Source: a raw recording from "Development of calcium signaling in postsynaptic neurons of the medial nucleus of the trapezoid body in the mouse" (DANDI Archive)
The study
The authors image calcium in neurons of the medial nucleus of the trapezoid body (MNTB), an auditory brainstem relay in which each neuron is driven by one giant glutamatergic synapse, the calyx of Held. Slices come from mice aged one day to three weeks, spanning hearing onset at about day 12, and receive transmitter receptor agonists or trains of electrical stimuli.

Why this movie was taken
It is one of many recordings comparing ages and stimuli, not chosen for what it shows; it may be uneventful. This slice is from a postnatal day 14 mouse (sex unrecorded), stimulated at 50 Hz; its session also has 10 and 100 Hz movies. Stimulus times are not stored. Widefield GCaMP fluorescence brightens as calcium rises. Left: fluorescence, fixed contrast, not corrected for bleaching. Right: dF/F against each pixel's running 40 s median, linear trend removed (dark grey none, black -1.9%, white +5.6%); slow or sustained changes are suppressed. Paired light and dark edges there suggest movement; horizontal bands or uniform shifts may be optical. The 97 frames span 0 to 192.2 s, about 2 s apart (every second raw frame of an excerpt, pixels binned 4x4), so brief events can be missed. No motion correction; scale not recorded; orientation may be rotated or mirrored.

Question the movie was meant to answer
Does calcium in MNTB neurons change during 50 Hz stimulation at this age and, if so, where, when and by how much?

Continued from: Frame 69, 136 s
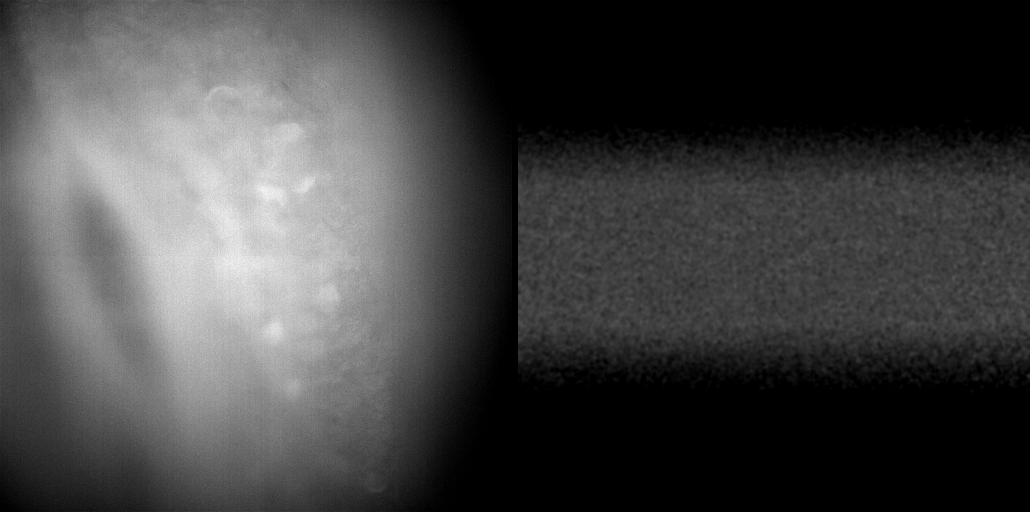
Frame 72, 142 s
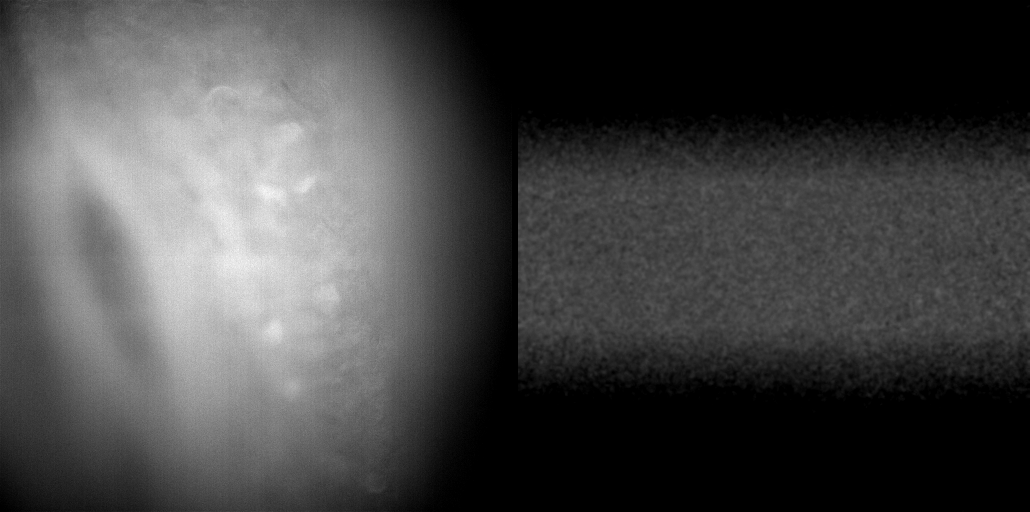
The MNTB neurons show no calcium transient over these six seconds. The central somata, in the evenly lit zone, stay level with the neuropil around them in all four samples and keep their outlines, and the zone as a whole changes by no more than about two tenths of a percent. Six seconds is too short for the running median to absorb a rise, so calyces driving these cells hard enough to build up calcium should have left soma-shaped peaks or a broad lift. A small load cleared within the two seconds between samples could still be missed.

The outer dimming, which swung within two seconds before, now almost stands still and retreats only slightly outward, equally over tissue and nearly empty margin. That fits a slow phase of the suspected illumination beat, not extrusion by pumps. The uppermost arc-shaped cell remains below the display limit and the lowest soma sits at its edge, so neither can be judged, nor can the rounded patch seen at 134 s.

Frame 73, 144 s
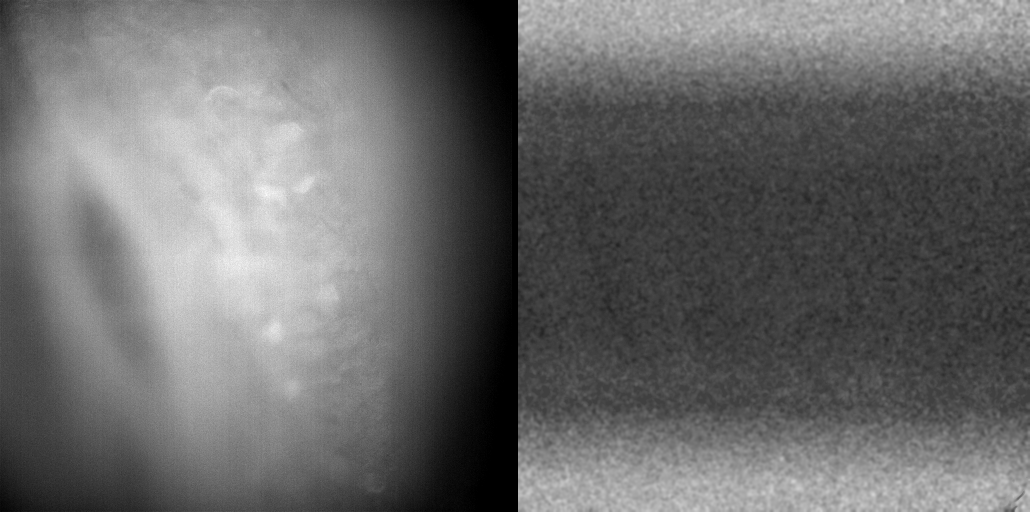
The MNTB neurons again show no calcium rise of their own, and cells that could not be judged at 142 s can now be assessed. The zones that held the uppermost arc-shaped cell and the lowest soma rebound from below the display limit within two seconds. The lowest soma returns to near baseline level with its neuropil, and the arc sits at the inner edge of a brightened zone without a peak of its own. The nearly empty margin rebounds equally, so this is illumination or readout rather than calyceal calcium entry.

The central somata dim very slightly with the tissue and margin around them, keeping their outlines. No cell stands out as retaining or clearing a 50 Hz load.

The ring-like patch seen at 134 s does not reappear in the textured tissue beyond the lowest soma. A calcium rise sustained for ten seconds is therefore unlikely there; a drifting particle still fits, though a brief transient hidden by the dimming cannot be excluded.

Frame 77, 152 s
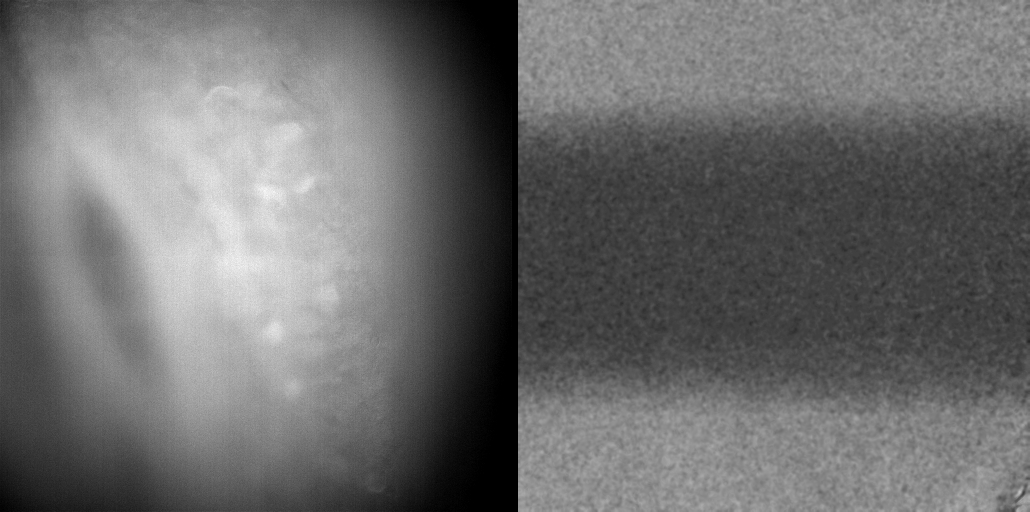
The MNTB neurons show no calcium rise of their own over these eight seconds. The central somata stay level with the neuropil around them in every sample and keep their outlines, so no calyx-driven load is visibly building up in them.

The outer zones are weakly raised at 146 s, brighten strongly to 150 s and partly fall back by 152 s. By then their boundaries reach inward past the uppermost arc-shaped cell and close to the lowest soma. Both cells follow the lift of their surroundings, which extends equally over the nearly empty margin, so calcium entry is not needed to explain it.

The paired light and dark edges that strengthen far from the cell group, from 146 s on, lie in that dim margin, where no bright soma is seen. A drifting particle or slight movement is likelier than active cells. If the 50 Hz train ran here, its somatic calcium stayed undetected; the stimulus may also have been absent.

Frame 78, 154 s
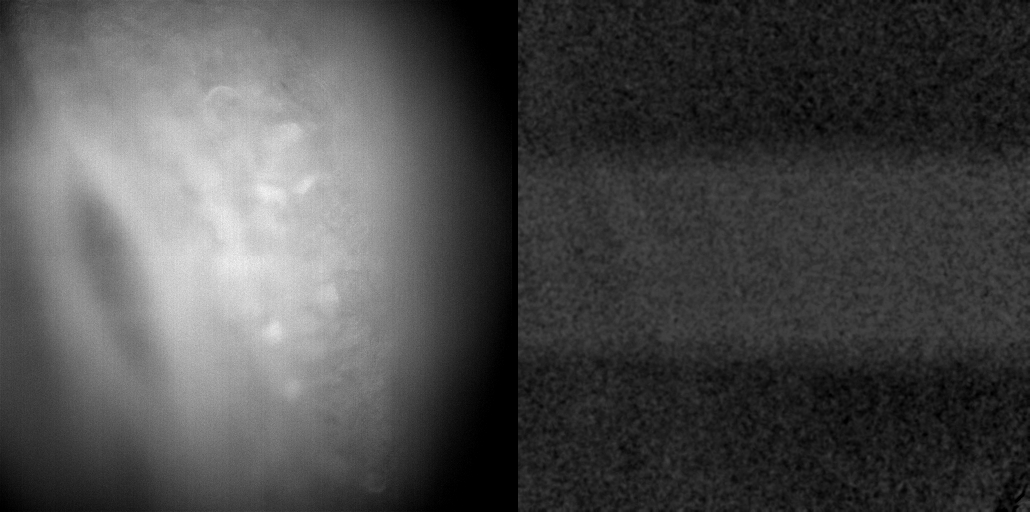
The MNTB neurons show no calcium change of their own as the outer zones swing from brightened to roughly a percent below baseline within two seconds. The uppermost arc-shaped cell, the soma just below it and the lowest soma dim with the neuropil and nearly empty margin at their own levels, and each keeps its outline. Extrusion after a calyx-driven load would leave cells decaying from peaks of their own, and none had one at 152 s, so illumination or readout remains the likelier cause.

The central somata stay near baseline with the tissue around them and leave no soma-shaped residue. The lower bright soma nearest the zone's edge also shows no local peak. Any 50 Hz load in these cells was therefore too small to see or was cleared between samples, or the calyces were not being driven.

The paired edges in the far dim margin persist only faintly, consistent with a particle or slight movement there.

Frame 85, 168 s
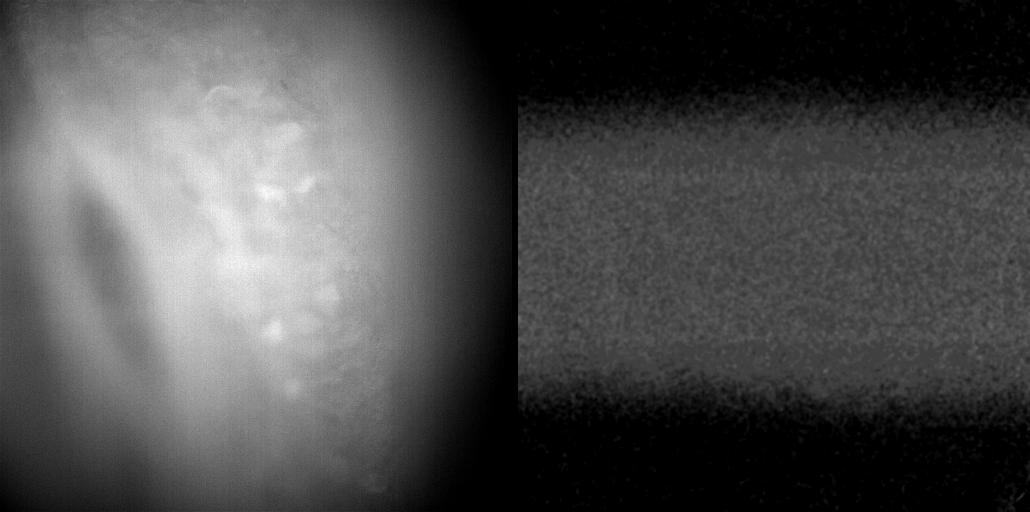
The MNTB and its surroundings begin to regain the fluorescence lost after 92 s, with no soma rising ahead of the rest. From 154 to 168 s the central cells and neuropil climb by about 1.5%, and the dim margin by less, as it had fallen by less. Calcium driven by calyces can look broad in this kind of image, but trains in younger slices of the same study raise the field within a few seconds and then decay, whereas this climb is gradual. Slow recovery of focus, slice position or illumination is likelier.

The 40 s running median hides most of the climb: dF/F shows a lift of only about a quarter percent at 166 to 168 s. The unnaturally noiseless central patch at 164 s, where pixels probably equal their own running median, fits a steadily changing signal.

The outer zones almost recover at 156 s, dim mildly to 160 s, then lie below the display limit from 164 s. This again looks like illumination or readout. The uppermost arc-shaped cell and the lowest soma sit in the graded borders, where a small response could be hidden. The paired edges in the far margin persist faintly, favouring a particle or slight movement over a calcium transient.

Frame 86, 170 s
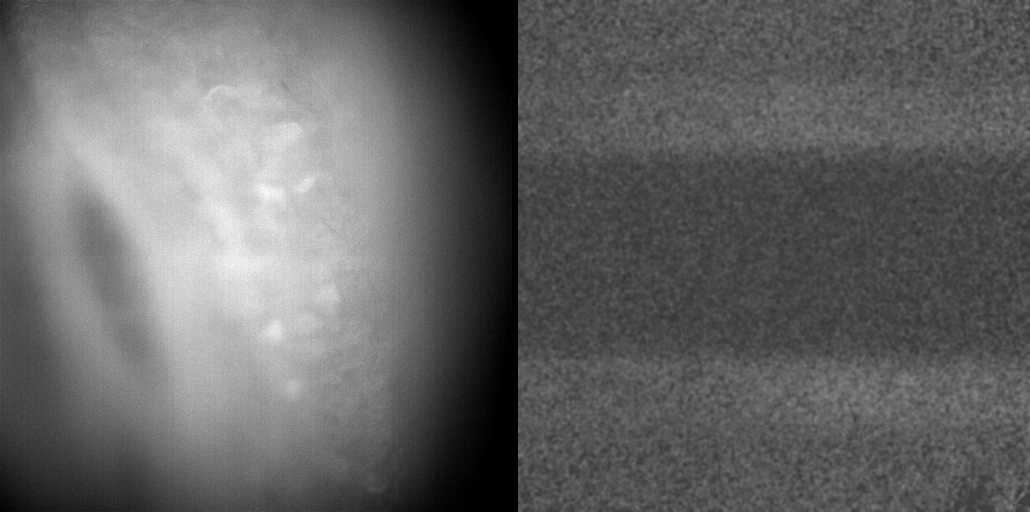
The MNTB neurons show no calcium rise of their own as the outer zones recover from below the display limit within two seconds. The uppermost arc-shaped cell, the soma just below it and the lowest soma now lie in weakly raised strips bordering the central zone, but none adds a soma-shaped peak. The strips cross neuropil and nearly empty margin alike, so changing illumination or readout explains them better than calyceal calcium entry.

The central somata hold almost all of the fluorescence regained by 168 s, together with the tissue and margin around them. Their dF/F eases by only about a tenth of a percent, so nothing here looks like pumps clearing a 50 Hz load. A small load cleared between samples remains possible, as does absent stimulation.

The paired edges in the far margin are again visible, still favouring a particle or slight movement.

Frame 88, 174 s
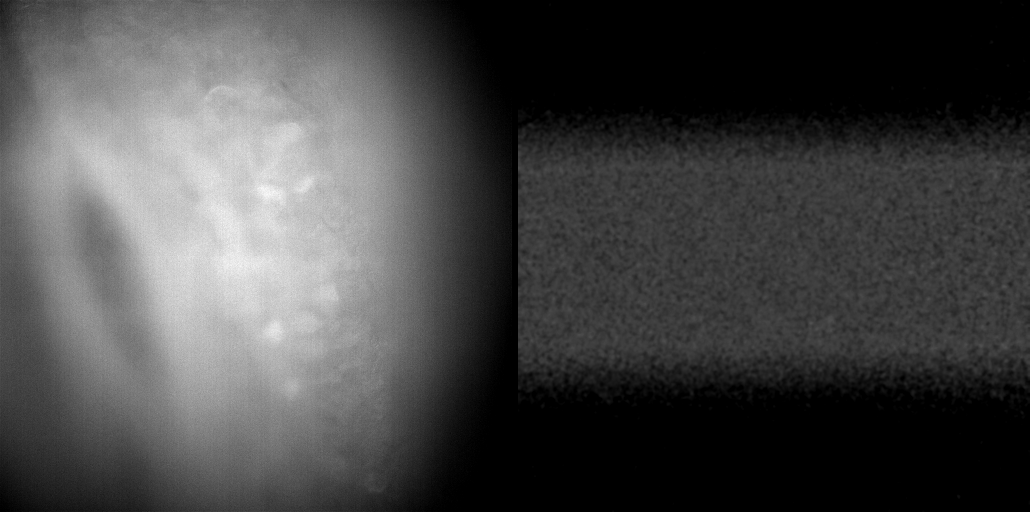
The MNTB neurons show no calcium rise of their own over these four seconds. The central somata keep their outlines and stay level with the neuropil and nearly empty margin at both samples, with no soma-shaped peak to mark a calyx-driven load building up or being cleared.

The outer cells are a poor test. At 172 s the uppermost arc-shaped cell lies in an unnaturally noiseless zone, probably equal to the running median, while the lowest soma sits in a faintly raised strip without a peak of its own. By 174 s the arc has dropped below the display limit and the lowest soma lies in the steep dark border, each along with its surroundings. A fall this fast and aligned to camera rows is again illumination or readout, not pumps extruding calcium.

A 50 Hz response in the central cells therefore remains undetected; small loads cleared between samples and absent stimulation are both still possible.

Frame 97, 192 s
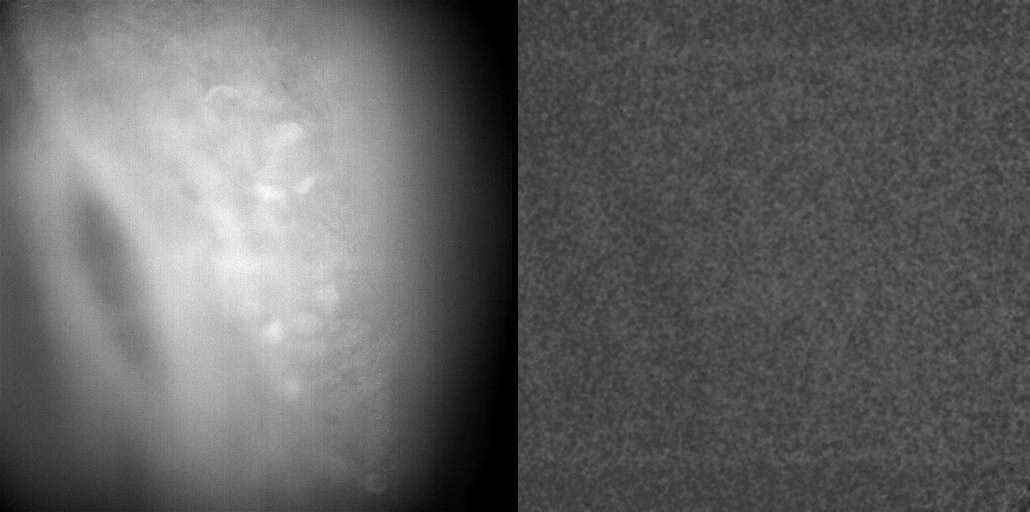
The MNTB neurons end the recording without a detectable calcium response to 50 Hz input, in one of its fairest stretches. From 176 s the whole cell group, from the uppermost arc to the lowest soma, lies inside the gentler middle zone, and no soma leaves its own dF/F peak. The outer bands retreat outward, reverse by 188 s and nearly vanish by 192 s, still along camera rows.

The middle zone continues its partial recovery, gaining about 1% by 190 s, of which dF/F shows about half a percent. The lift spans somata, neuropil and nearly empty margin, a little less beside the dark strip, and is far slower than the train responses of younger slices in the same study. A slow change in focus or illumination is likelier than calcium accumulating, though a field-wide calcium component cannot be excluded. The cells end about 2% below their level before 92 s.

Across the movie, no 50 Hz response is established. Small loads per spike, rapid clearance, sustained rises hidden by the running median, failed recruitment of calyces and absent stimulation all remain possible, so this is not evidence that day 14 neurons lack calcium entry.

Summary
Each MNTB neuron normally receives one calyx of Held. Calyceal glutamate depolarises it, spikes open calcium channels, and buffers, pumps and stores restore resting calcium. GCaMP would report a load only if entry during the train outpaced clearance enough to be sampled.

No soma produced a brief calcium peak between 0 and 192 s; the four other central somata never departed more than about 0.2% from their surroundings in dF/F. One cell did change slowly: the second-lowest bright soma gained roughly three quarters in fluorescence over its surroundings between 0 and 60 s, fastest at 40 to 48 s, then plateaued while neighbouring somata faded.

From 92 s the whole field dimmed, by about 3% at the cells within 10 to 12 s, while the slice shifted slightly from 94 s and then crept sideways. Roughly half of this loss returned between 154 and 190 s. The running median hides most of both changes. Large outer-zone swings (brightening at 2, 12, 24 and 150 s; deep falls at 60, 82, 136-142 and 164 s) crossed cells, neuropil and nearly empty margin along camera rows, so they were probably illumination or readout.

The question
The movie does not clearly answer it. No calcium rise attributable to 50 Hz stimulation was detected, so no response time, place or size can be given. In postnatal day 7 and 8 slices from the same study, trains raise the whole field by about 3 to 10% within seconds, decaying over seconds, and in the day 8 slice a few somata rise further. No comparable lift appears here in the central zone, where brief dF/F changes stayed within about 0.6%. The day 7 rise, recorded over the same span, begins at 96 s, close to the dimming here; the train may have fallen there, but stimulus times are not stored and the sign is opposite to calcium entry. Small loads, brief events between samples, slow rises and failed calyceal recruitment are not excluded, so this is not evidence that day 14 neurons fail to respond.

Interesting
1. The second-lowest soma brightened alone, without shrinking at half height. A slow calcium rise in a damaged or depolarised cell is plausible; a local movement into view is the main alternative. The brightening is clear, its cause is not. Z-stacks, a calcium-insensitive co-label and a viability dye would separate these.

2. The dimming from 92 s began about one sample before the slice measurably moved, and scaled with brightness across cells, neuropil and margin. Focus or light-path change is simplest; swelling evoked by the stimulus, known to alter light transmission in other slices (PMC3585794), is a guess. Logged stimulus times and a trial without stimulation would test it.

3. The uppermost cell shows a bright rim around a dimmer centre, most complete at 192 s, whereas several somata look filled. The rim may be cytoplasm around a GCaMP-excluding nucleus; filled cells may be out of focus, or damaged with nuclear GCaMP. A separate rounded outline near the lower tissue edge also looks fuller late in the movie, but it lies about three soma widths from the 134 s patch, so the two are probably different structures. Confidence is low. Confocal stacks with nuclear and viability dyes would help.

